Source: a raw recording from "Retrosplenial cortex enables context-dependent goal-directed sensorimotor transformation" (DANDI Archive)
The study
Thirsty head-fixed mice learn to lick for water within 1 s of a brief single-whisker deflection, but only during one of two background noises; licking after a tone is always rewarded. The collection was made to study how context changes cortical activity between sensation and movement.

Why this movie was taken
It is one of many sessions, not chosen for its content. Awake mouse PB188 (VGAT-ChR2 inferred, so blue light should excite inhibitory neurons) carries jRGECO1a; brighter means more population calcium. One widefield dF/F panel shows left dorsal cortex through the skull: anterior right, lateral up, midline along the bottom. Four 5 s trials are joined, so the picture jumps at 5, 10 and 15 s. Tones: 1, 6 and 11 s (the first in brown noise, whisker unrewarded); whisker deflection: 16 s (pink noise, whisker rewarded). First licks: about 1.4, 6.5, 11.4 and 16.6 s, all with water. Each laser period lasts 1 s from stimulus onset: at x 83%, y 31%; off the left edge (control); x 72%, y 89%; off the left edge. A bright spot under the laser is artefact. Frames average five raw frames (0.1 s); pixels 27.8 µm before 2x enlargement. Single cells are unresolved; blood volume and movement are uncorrected.

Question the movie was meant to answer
Where and when does cortical fluorescence change around stimuli, licking and laser light, and does it differ between trials?

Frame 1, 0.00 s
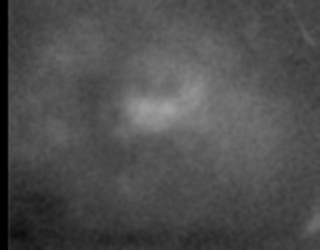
The left dorsal cortex of an awake mouse is active before any cue: one second ahead of the first tone, a central, mid-lateral patch already carries a raised jRGECO1a signal, with an arm curving forward and laterally. From its position this is probably somatosensory cortex, perhaps engaged by spontaneous whisking or limb and postural movement, though neither behaviour is visible and uncorrected blood volume or motion could contribute. The medial cortex in the close-up is low and even, and the posterior medial corner is lowest, so activity is regional rather than uniform.

jRGECO1a brightens when spiking and synaptic input let calcium into neurons, so each point sums many cell bodies and much neuropil. In mice generally, whisker input travels through brainstem and thalamus to the barrel cortex, then on to secondary somatosensory and motor areas; frontal and tongue-jaw motor areas help turn sensation into licking.

The task asks how background noise gates that route: the same whisker deflection pays in one noise only, while a tone always pays. Blue light should drive ChR2 in GABAergic neurons, silencing nearby pyramidal cells and testing whether a site is needed. No stimulus, rewarded lick or laser has acted yet, so this pattern is spontaneous.

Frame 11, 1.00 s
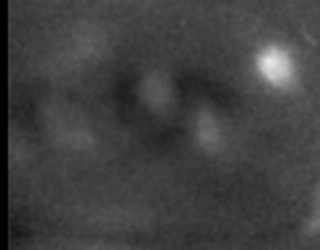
Before the tone, this cortex swings through its own suppression and rebound. The central, probably somatosensory, patch fades, and from about 0.3 s an oblique band loses jRGECO1a signal. By atlas position it runs from tongue-jaw sensory cortex through tongue-jaw motor to anterolateral motor cortex, the network for licking. The loss is not smooth: the band is dark at 0.3, 0.5 and 0.7 s and partly refilled at 0.4, 0.6 and 0.8 s, swinging by about 2 to 3.5% between frames. This is a rhythm near 5 Hz, sampled about twice per cycle and too fast for blood-volume change. Synchronous bursts and pauses in a connected orofacial network would produce it; what drives it, with no cue present, is a guess.

At 0.8 s a mid-lateral focus just behind the band is bright; by 0.9 to 1.0 s it has shrunk and a smaller one has strengthened anteromedially.

The 1.0 s frame already includes the tone's onset, and a posterolateral patch at the position of auditory cortex steps up by about 1%, probably the first cortical sign of hearing. The intense anterolateral spot is laser artefact, hiding local neurons, and the dim zones predate the light, so they are not evidence of optogenetic inhibition.

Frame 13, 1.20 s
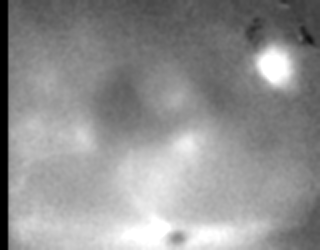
The cortex enters a broad active state within 0.2 s of the tone, before the first lick at about 1.4 s. jRGECO1a signal rises almost everywhere by 1.1 s, then climbs steeply along the midline and in an oblique arm reaching the anteromedial focus. These are probably retrosplenial, medial motor and limb-trunk sensorimotor areas. In other mouse work, firing spreads rapidly to all recorded regions after a learned auditory cue (PMC8285666), so this probably mixes hearing with arousal and action preparation. Auditory cortex, the first to step up, gains about 2% more by 1.1 s, but medial cortex then far exceeds it, so the response is passed on rather than held in the sensory area.

The mid-lateral focus brightens briefly at 1.1 s, then becomes diffuse, while its posterior neighbour, probably whisker cortex, stays low: the earlier sensory pattern is being reshaped, not simply amplified.

In other trials of this mouse, laser light without a cue raised no medial signal, and a tdTomato mouse performing the task showed almost none this soon, so scatter, blood volume and movement explain little of the rise, though motion may sharpen the midline. Frontal cortex rises less than medial cortex; local inhibition could contribute but is not isolated here.

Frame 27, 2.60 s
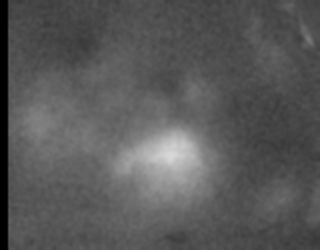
The cortex shifts from a broad, cue-related state to a confined one as the mouse licks and gets water. At about 1.4 s, the first lick, the mid-lateral focus brightens sharply, and its timing and place suggest mouth or face input. The widespread jRGECO1a signal falls by 1.7 s, while the medial patch persists, strengthens at 2.4 s and shrinks by 2.6 s. From its position this is probably limb-trunk sensorimotor cortex, kept active by continued posture and limb movement during drinking, though no body is visible. The low zone behind the focus, probably whisker cortex, deepens to 1.7 s and then fills in, so sensory regions do not rise together.

The laser ends at 2.0 s. The illuminated anterolateral cortex shows no obvious rebound, and its residual glow fades. The medial surge follows light offset, so released inhibition could contribute, but licking and movement explain it equally well. The midline signal fades gradually; blood volume or movement could contribute.

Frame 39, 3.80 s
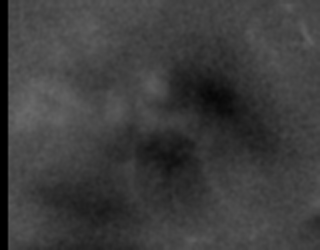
The cortex moves from sustained, movement-related activity into a patterned low state, more than a second after the laser ended. The medial, probably limb-trunk, patch loses most of its jRGECO1a signal by 2.8 s, then fades slowly until about 3.3 s. This suits a sharp drop in excitatory drive followed by calcium clearance and slow indicator decay, perhaps as drinking movements wane, though later licks are not visible. As it fades, a far posterior patch, probably visual cortex, is briefly raised at about 2.7 s, so the areas do not quieten together.

Probable whisker cortex brightens at 3.3 to 3.6 s, while its anterior neighbour darkens. By 3.8 s that loss forms an oblique band centred on tongue-jaw sensory cortex and reaching toward frontal motor cortex, and the medial patch and posteromedial cortex are also low, while the visual patch begins to rise again.

The band resembles the pre-tone dip in the same orofacial network, suggesting a recurring pause rather than a laser effect. Delayed blood-volume increase could darken the previously active patch, but the abrupt, joint onset favours reduced excitation.

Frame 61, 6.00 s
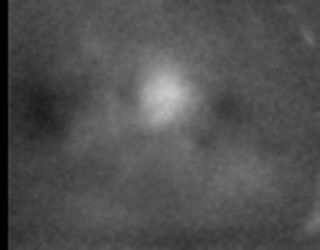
The cortex passes through repeated deep lows, then comes back up. The medial, probably limb-trunk, patch recovers by 4.2 s, but the oblique band over tongue-jaw sensory and frontal motor cortex stays dim and by 4.5 s merges into one very large low, below the display floor over about a fifth of the cortex. It hollows at 4.7 s around a mid-lateral focus, deepens again at 4.8 s and clears by 4.9 s, when visual cortex, raised until then, becomes the low. Falling and recovering within 0.1 to 0.2 s suits repeated withdrawals of excitation in connected orofacial sensory and frontal areas. A vessel and the midline stand out, so blood volume may add a slower part.

A new trial begins at 5 s with the same tongue-jaw band already dim; it is deepest near 5.2 s and gone by 5.6 s, before any cue, strengthening the case for a recurring spontaneous state.

At 5.9 s a compact mid-lateral focus brightens abruptly and persists at 6.0 s. It lies between whisker and tongue-jaw cortex, so probably represents the face, and it precedes the tone. In the 6.0 s frame, which includes the tone's onset, a small auditory-cortex patch steps up by about 1%. The laser is off the brain.

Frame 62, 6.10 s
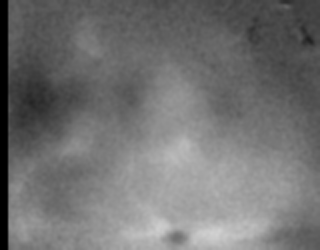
The tone moves the cortex from a local sensory state to a broad medial one within 0.1 s, about 0.4 s before the first lick. The jRGECO1a signal jumps across probable limb-trunk, medial motor and retrosplenial cortex, strongest along the midline, while the mid-lateral face focus loses nearly half its signal and far posterior cortex stays low. The small auditory-cortex patch that stepped up in the tone's first frame brightens further, so the sensory area leads by about one frame and is then overtaken.

The first tone produced the same order with anterolateral cortex illuminated. Its return with the laser off the brain argues against local inhibition as the cause, and favours a shared arousal, orienting or action-preparation signal, probably carried by thalamic and neuromodulatory input.

The focus drops faster than jRGECO1a usually clears in single cells (half-decay about 0.39 s, PMC4846379), but equally fast falls occurred here with no cue, as at 0.2 s, so this speed is not special to the tone. Dark marks beyond the cortex edge and a dark midline spot appear together, suggesting movement; a tdTomato mouse performing the task shows almost no medial rise this early, so movement adds little.

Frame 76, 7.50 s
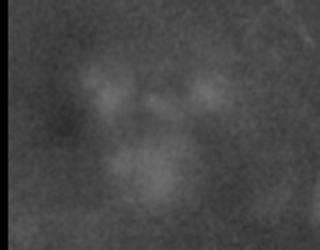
The cortex turns the broad tone response into intense, confined movement-related activity, then shuts most of it down. By 6.3 s, before the first lick at 6.5 s, jRGECO1a signal surges in the probable limb-trunk patch and a separate anterior zone at the edge of tongue-jaw sensory cortex. Both fit postural and orofacial preparation. The medial core peaks at 6.5 to 6.6 s as the anterior zone spreads toward frontal motor cortex, suggesting added sensory and motor drive from licking.

Probable whisker cortex stays low between them, with a sharp border, so drive is selective; local inhibition is possible. After 6.6 s the surrounding signal recedes first, and the core falls steeply only between 7.0 and 7.3 s. By 7.5 s weak patches remain, while part of the former low zone brightens.

This surge needs no laser on cortex, so release from inhibition need not explain the later medial surge in trial one. The dark midline spot persists to about 7.2 s, past the end of the control light, so sustained movement explains it better than scattered light.

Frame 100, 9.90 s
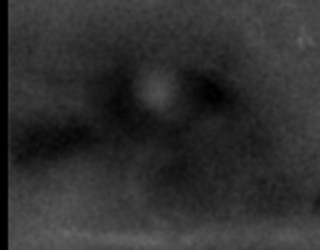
The cortex passes from fading tone- and lick-related activity into a new orofacial surge, then a deep low that begins in visual cortex, without a new cue. The medial, probably limb-trunk, patch shrinks by 7.9 s and dissolves by 8.3 s, suggesting weakening postural drive. Signal then builds slowly from 8.3 to 9.1 s into an oblique band over tongue-jaw sensory and motor cortex toward anterolateral motor cortex. Renewed licking would recruit it, but is not visible.

Meanwhile probable retrosplenial cortex dims at 8.9 s and visual cortex from 9.1 s. The visual low deepens by 9.4 s, eases at 9.5 s, and by 9.8 s falls below the display floor across most of posterior cortex. The orofacial band collapses by 9.5 s and joins the low only at 9.8 s, so the shutdown runs from posterior to frontal areas. A compact mid-lateral focus persists, so some local input probably continues. By 9.9 s the low is already lifting, most strongly posteriorly.

Trial one had a similar late low after cortical illumination; its return after control light argues that the laser is not required. Vessels stand out from about 8.3 to 9.8 s, so blood volume may add a slow part, but the final fall and partial recovery, each within 0.1 to 0.2 s, are too fast for it.

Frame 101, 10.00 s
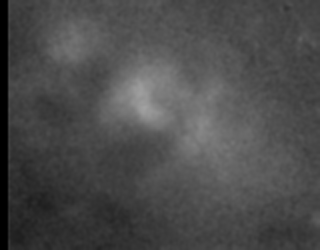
The cortex is now in the opening state of a new trial, one second before its tone, so the apparent flip from a deep low to raised activity is the join between recordings, not a 0.1 s rebound. The low was already easing at 9.9 s, but how it ended is unseen.

Probable whisker or face cortex carries a raised jRGECO1a signal in a curved mid-lateral focus, with a weaker patch anteromedial to it, probably face or forelimb sensorimotor cortex, while posteromedial cortex stays low. The weaker signal reaches into the tongue-jaw and frontal zone that dimmed in earlier lows. Now sensory and motor parts are high together, which supports a coupled sensorimotor network, known in mice to be reciprocally connected. Spontaneous whisking or face movement could drive it, but neither is visible.

A separate posterolateral patch is also raised. It sits at the position of auditory cortex, and ongoing background noise is one possible input. No cue, lick or laser has acted in this trial, so the pattern is spontaneous, resembling the start of trial one.

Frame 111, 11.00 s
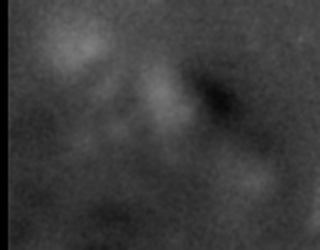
The sensorimotor cortex runs through rapid alternating highs and lows before the tone. The mid-lateral focus spreads forward at 10.1 s and hollows by 10.2 to 10.3 s. At 10.4 s tongue-jaw and frontal motor cortex go low while the mid-lateral zone is still bright; at 10.5 s they partly recover and the mid-lateral zone is the deep low; by 10.7 to 10.8 s the low is back over tongue-jaw sensory cortex.

The low therefore alternates between neighbouring face and tongue-jaw areas rather than travelling once from back to front. Local excitation that recruits inhibition, or a rhythm near 5 Hz with different phases in each area, could do this. It refines the shared-pause reading: coupled areas need not fall together.

At 10.9 s a strong mid-lateral focus returns with a partner at probable whisker motor cortex, then both weaken by 11.0 s, before any tone-locked medial rise. The posterolateral, probably auditory, patch is raised for most of this second, then steps up by about 1.4% at 11.0 s, the frame that includes the tone's onset: probably the earliest response to sound. No clear laser spot shows at the anteromedial target yet, and these lows precede the light.

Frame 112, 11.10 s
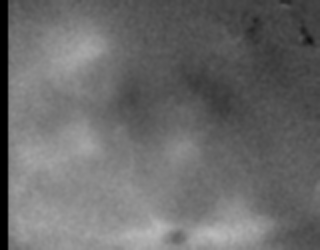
The tone again switches this cortex within 0.1 s from a patchy sensory state to a broad medial and posterior one, about 0.3 s before the first lick. jRGECO1a signal rises strongly along the midline and across probable retrosplenial and visual cortex. Retrosplenial cortex rose after the second tone too, but far posterior visual cortex stayed low then, so the posterior reach of a shared arousal or orienting input varies by trial.

The mid-lateral focus, already fading before this frame, is lost, leaving a low there and a weaker focus more medially, while the tongue-jaw low only partly fills. Auditory cortex, having stepped up in the tone's first frame, gains about 2% more, then is outpaced by posteromedial cortex. The order is the same as before: sensory area first, medial cortex one frame later.

The laser now targets anteromedial, probably whisker motor, cortex. A small bright patch at the target may be artefact and could mask silencing, while frontal cortex on either side of it is dimmer than after the second tone; medial activation farther back is not prevented. The dark midline spot and edge marks return, so movement remains likely, though it explains little of such an early rise in tdTomato mice.

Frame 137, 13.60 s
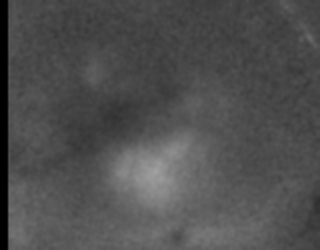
The cortex moves from a broad cue state into lick-related mouth-face activity, then into a smaller, probably postural one. By 11.4 s, at the first lick, jRGECO1a signal is high in the tongue-jaw focus, limb-trunk patch and posteromedial cortex, while probable whisker cortex between them stays low. Posterior activity recedes first, but the tongue-jaw focus stays strong through 12.5 s, fitting sustained oral input and motor drive. It falls steeply at 12.6 s, leaving the limb-trunk patch active until 13.6 s, with a second peak at 13.0 s, perhaps as limb support outlasts licking.

Medial frontal cortex on either side of the laser site stays dim while the light is on, about 1 to 2% below its level in the second trial soon after the tone. It steps up by about 1.5% at 12.1 s, one frame after light-off, while tongue-jaw cortex does not change. Timing and place fit pyramidal cells released from local inhibition, although the limb-trunk patch rises too and this is one trial. Tongue-jaw activation evidently proceeds despite the light.

The small peak at the target disappears at that moment, as artefact would, but the bright midline strip, dark spot and edge marks outlast the laser, so sustained movement explains them better than scattered light.

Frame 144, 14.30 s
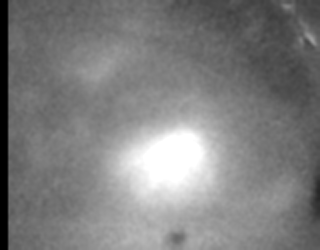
The limb-trunk sensorimotor cortex launches a strong new burst with no cue, 1.8 s or more after the laser ended. jRGECO1a signal is steady until 13.7 s, rises at 13.8 s, is intense by 14.0 s, eases slightly at 14.1 s and climbs to its highest, display-saturated level by 14.3 s. The two-step rise suggests repeated bouts of input, probably limb or postural movement returning sensory feedback while motor drive is high, though no limb is visible.

The peak moves about 0.4 mm, from the patch's posteromedial core to its anterolateral edge, and is there by 14.0 s. In mouse maps forelimb cortex lies anterolateral to hindlimb cortex, so forelimb input may now dominate. Tongue-jaw cortex rises by about 3% against at least 5% in the patch, arguing against licking alone.

The posterolateral patch and much of cortex brighten too, filling the whisker-cortex low by 14.3 s, while far anterolateral cortex stays low; arousal could add this broad component. The sharper midline spot and edge marks suggest real movement, which may inflate the signal. This fresh surge means the patch was not simply an outlasting, lick-related tail.

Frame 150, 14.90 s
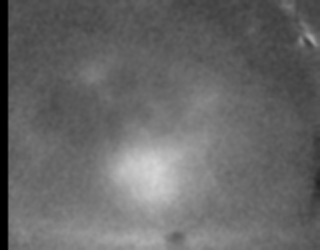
The limb-trunk sensorimotor cortex ends its burst, and its probable forelimb part gives way first. The saturated core shrinks through 14.5 s, the jRGECO1a signal drops steeply by 14.6 s, and the decline then slows. Meanwhile the peak returns from the anterolateral edge to the posteromedial core by 14.8 s, where signal is still high at 14.9 s. Forelimb drive probably stopped while hindlimb or trunk input continued, supporting two overlapping limb representations rather than one patch fading evenly. Slow calcium clearance and indicator decay could also prolong the tail.

Surrounding cortex dims at the same steep step, suggesting that a shared arousal or movement signal is withdrawn too. The midline is briefly brighter at 14.5 s, and probable visual cortex brightens slightly, then begins to fade by 14.9 s but stays above baseline. The posterolateral patch shrinks to a small focus, while a faint mouth-face focus emerges.

The edge marks weaken around the drop and later sharpen, so movement may exaggerate its speed. No cue or laser explains this ending.

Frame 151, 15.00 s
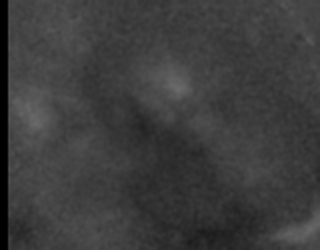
The cortex is now in the opening state of the whisker trial, one second before the deflection, so the loss of the limb-trunk burst is the join between recordings, not a 0.1 s shutdown. How that burst ended remains unseen.

This trial starts flatter than the previous ones: jRGECO1a signal is near its low baseline almost everywhere, with neither the raised focus of trials one and three nor the deep tongue-jaw low of trial two. It is lowest in an oblique zone that takes in the limb-trunk patch and reaches toward anteromedial cortex. The midline spot is gone and the edge marks are faint, so the mouse is probably moving less, with little postural drive.

Two weak foci remain. One is mid-lateral, between whisker and tongue-jaw cortex and so probably face cortex, where sparse face or whisker movement could supply input. The other is far posterior, probably visual cortex, as at the start of trial two. It lies toward the control laser site, but the light is still off, so it is spontaneous. The faint strip at the anteromedial edge could be vessel or movement.

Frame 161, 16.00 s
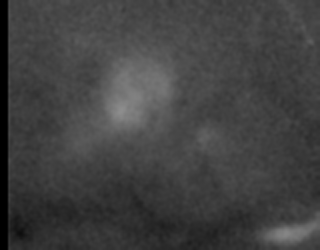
Around the whisker deflection, the probable whisker cortex builds a strong focus while medial cortex stays quiet. The weak mid-lateral focus hollows by 15.2 s, with jRGECO1a signal raised just behind and in front of it, and activity then consolidates posteriorly over whisker cortex by 15.5 s. Probable visual and neighbouring posterior cortex also brightens, so this phase may include an arousal component.

The focus falls sharply at 15.7 s as its anterior neighbour darkens, returns at 15.8 s and fades to a crescent at 15.9 s. Such rapid swings suggest packets of thalamic or recurrent excitation curbed by inhibition; a whisking bout is possible, but no whiskers are visible.

At 16.0 s, in the frame that includes the deflection, signal steps up by about 1.4%, centred on whisker sensory cortex and exceeding its surround by more than in any unstimulated frame. Deflections in another session of this mouse and in a second mouse raise the same spot in the same frame, so this added step is probably whisker-evoked, riding on an already active area. A faint anteromedial partner, probably limb sensorimotor cortex, is also present. Low limb-trunk signal argues against a large body movement, although the anteromedial edge strip, perhaps vessel or motion, strengthens.

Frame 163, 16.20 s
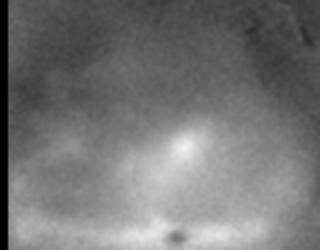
The cortex follows the whisker-evoked step with nearly the same broad medial switch as after the tones, well before the lick at about 16.6 s. Whisker cortex, having gained signal in the deflection's own frame, eases by 16.1 s and sinks into the background by 16.2 to 16.3 s, as a brief sensory response would. Face cortex just in front dips at 16.1 s. Meanwhile a compact patch, probably forelimb sensorimotor cortex, brightens close to the earlier anteromedial partner and intensifies with the midline and surrounding medial cortex. Auditory cortex, which stepped up at each tone, does not.

The first step therefore depends on the sense, while the medial state that follows one frame later is shared. In a no-lick deflection trial of this mouse in brown noise no such medial surge appeared, so it probably reflects arousal and preparation for action more than touch itself. In other mouse work, a rewarded whisker stimulus excites whisker cortex, briefly suppresses orofacial cortex and then activates much of the dorsal cortex (PMC8285666). Light is off the target cortex, so local inhibition is an unlikely cause.

The midline spot appears by 16.1 s and the edge marks by 16.2 s, suggesting early movement that may add to the medial rise.

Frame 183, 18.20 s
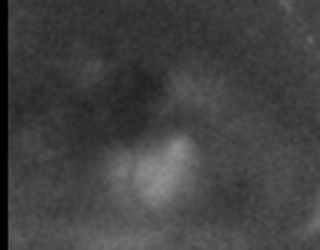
The cortex passes from the broad post-whisker state into mouth-face and limb activity around rewarded licking, then keeps mainly the limb part. By 16.5 s, just before the first lick, the compact, probably forelimb, focus has faded and the tongue-jaw focus has brightened, fitting a shift toward tongue-jaw preparation. By 16.8 to 16.9 s jRGECO1a signal has grown there and in the posterior limb-trunk core, suggesting licking feedback and postural drive. The two then separate: the limb core weakens by 17.3 s, while the tongue-jaw focus peaks again at 17.4 s and, after a brief dip, most strongly at 17.8 s, when the forelimb focus returns too. These half-second waves are too slow to be single licks and may follow lick bouts. Probable whisker cortex stays comparatively low.

By 18.2 s the frontal and midline signal has collapsed, but the limb-trunk patch, including its forelimb tip, persists, probably from continued limb input. The edge marks, dark midline spot and thin posterior line vanish with that collapse, well after light-off at 17.0 s. Movement and the broad medial state thus end together. Movement may be one of its drivers, but a tdTomato mouse licking for reward changes by only about 1 to 2% there, so most of the signal is probably calcium.

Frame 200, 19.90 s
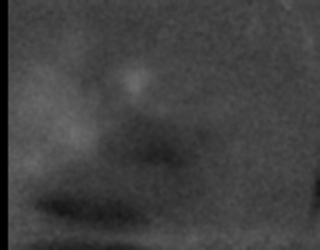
The cortex swaps limb-related activity for a face and posterior pattern as drinking-related movement probably ends. The limb-trunk patch loses most of its jRGECO1a signal by 18.5 s, including its forelimb tip, and is low by 18.8 s, fitting a sharp withdrawal of sensory feedback and motor drive followed by slower calcium and indicator decay. By 19.3 s this low is deep and a second has formed in posteromedial, probably retrosplenial, cortex. Delayed blood-volume increase could deepen the first.

Meanwhile from about 19.2 s a weak focus appears between whisker and tongue-jaw cortex, probably face cortex, while whisker cortex itself stays low until 19.6 s; by 19.9 s the focus narrows and lies closer to whisker cortex. Resumed whisking or face movement could drive it, though neither is visible. Probable visual and neighbouring posterior cortex brightens by 19.6 s, over 2 s after the control light ended, so scatter is not the cause. The retrosplenial low fills by 19.7 s, then returns by 19.9 s while posterior cortex stays raised, so neighbouring areas fluctuate separately.

Late lows thus recur in three of four trials, with or without light on cortex, though they differ in place; trial three instead produced a limb burst.

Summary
The mouse's dorsal cortex moves between local sensory activity, broad cue-locked states and body-related foci. jRGECO1a reports summed population calcium, so area names are inferred from atlas position. Before each stimulus, mid-lateral face and whisker cortex and the tongue-jaw to anterolateral motor band fluctuate spontaneously, sometimes alternating near 5 Hz. In the frame containing each stimulus the matching sensory area steps up: auditory cortex for the tones (1, 6, 11 s), whisker sensory cortex for the deflection (16 s). One frame later signal rises across medial cortex, before licking. Arousal, action preparation and movement probably all contribute.

Around licks, tongue-jaw and limb-trunk zones become active (6.3 to 7.0, 11.4 to 12.5, 16.5 to 17.9 s), while whisker cortex often stays low, suggesting that drive shifts to orofacial and postural circuits. Deep lows follow late in trials one, two and four (about 4.5 to 4.8, 9.8 and 19.3 s). Trial three instead produces an uncued limb-trunk burst from 13.8 s, still fading at 14.9 s. Signal jumps at 5, 10 and 15 s are joins between trials.

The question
Largely answered for where and when, in single trials. A stimulus-specific step (about 1 to 1.4%) comes first, then medial cortex gains about 5 to 7% within 0.3 s in all four trials; tongue-jaw and limb-trunk cortex follow around licks. No-stimulus laser trials in this mouse and no-lick deflections show no such medial surge, and a tdTomato mouse performing the task shows almost none this early, so scatter, blood and motion explain little of it. Movement and blood may add 1 to 2% later. Trials differ in starting state, aftermath and visual-cortex reach, larger in trials one and three than two and four. With the laser on anteromedial cortex, its flanks stay dim and step up by about 1.5% at 12.1 s, one frame after light-off, which fits release from local inhibition; control trials show no such step, but it is one trial. Artefact hides the anterolateral target. All trials were licked and rewarded, with one whisker trial, so context gating cannot be tested.

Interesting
1. Sensory cortex leads and medial cortex follows by about 0.1 s, with the first step specific to the sense. Confidence is moderate to high for the order, though four trials at 0.1 s cannot give latencies. Full-rate frames averaged over many trials, split by lick and no lick, would test it.

2. Tongue-jaw to anterolateral motor cortex repeatedly goes low (0.3 to 0.7, 3.8 to 4.8, 5.0 to 5.4, 10.4 to 10.8 s), at times flickering near 5 Hz. The flicker is absent from the tdTomato mouse and too fast for blood, so it is probably neural; confidence is moderate. It may be a synchronous idling rhythm or pauses in the licking network. Raw-rate imaging with jaw video and electrodes in both areas would separate these.

3. The uncued burst shifts about 0.4 mm to the limb-trunk patch's anterolateral edge by 14.0 s, then back by 14.8 s. This may reflect forelimb movement against hindlimb or trunk input. Confidence is low to moderate. Limb video and sensory mapping in this mouse would test it.

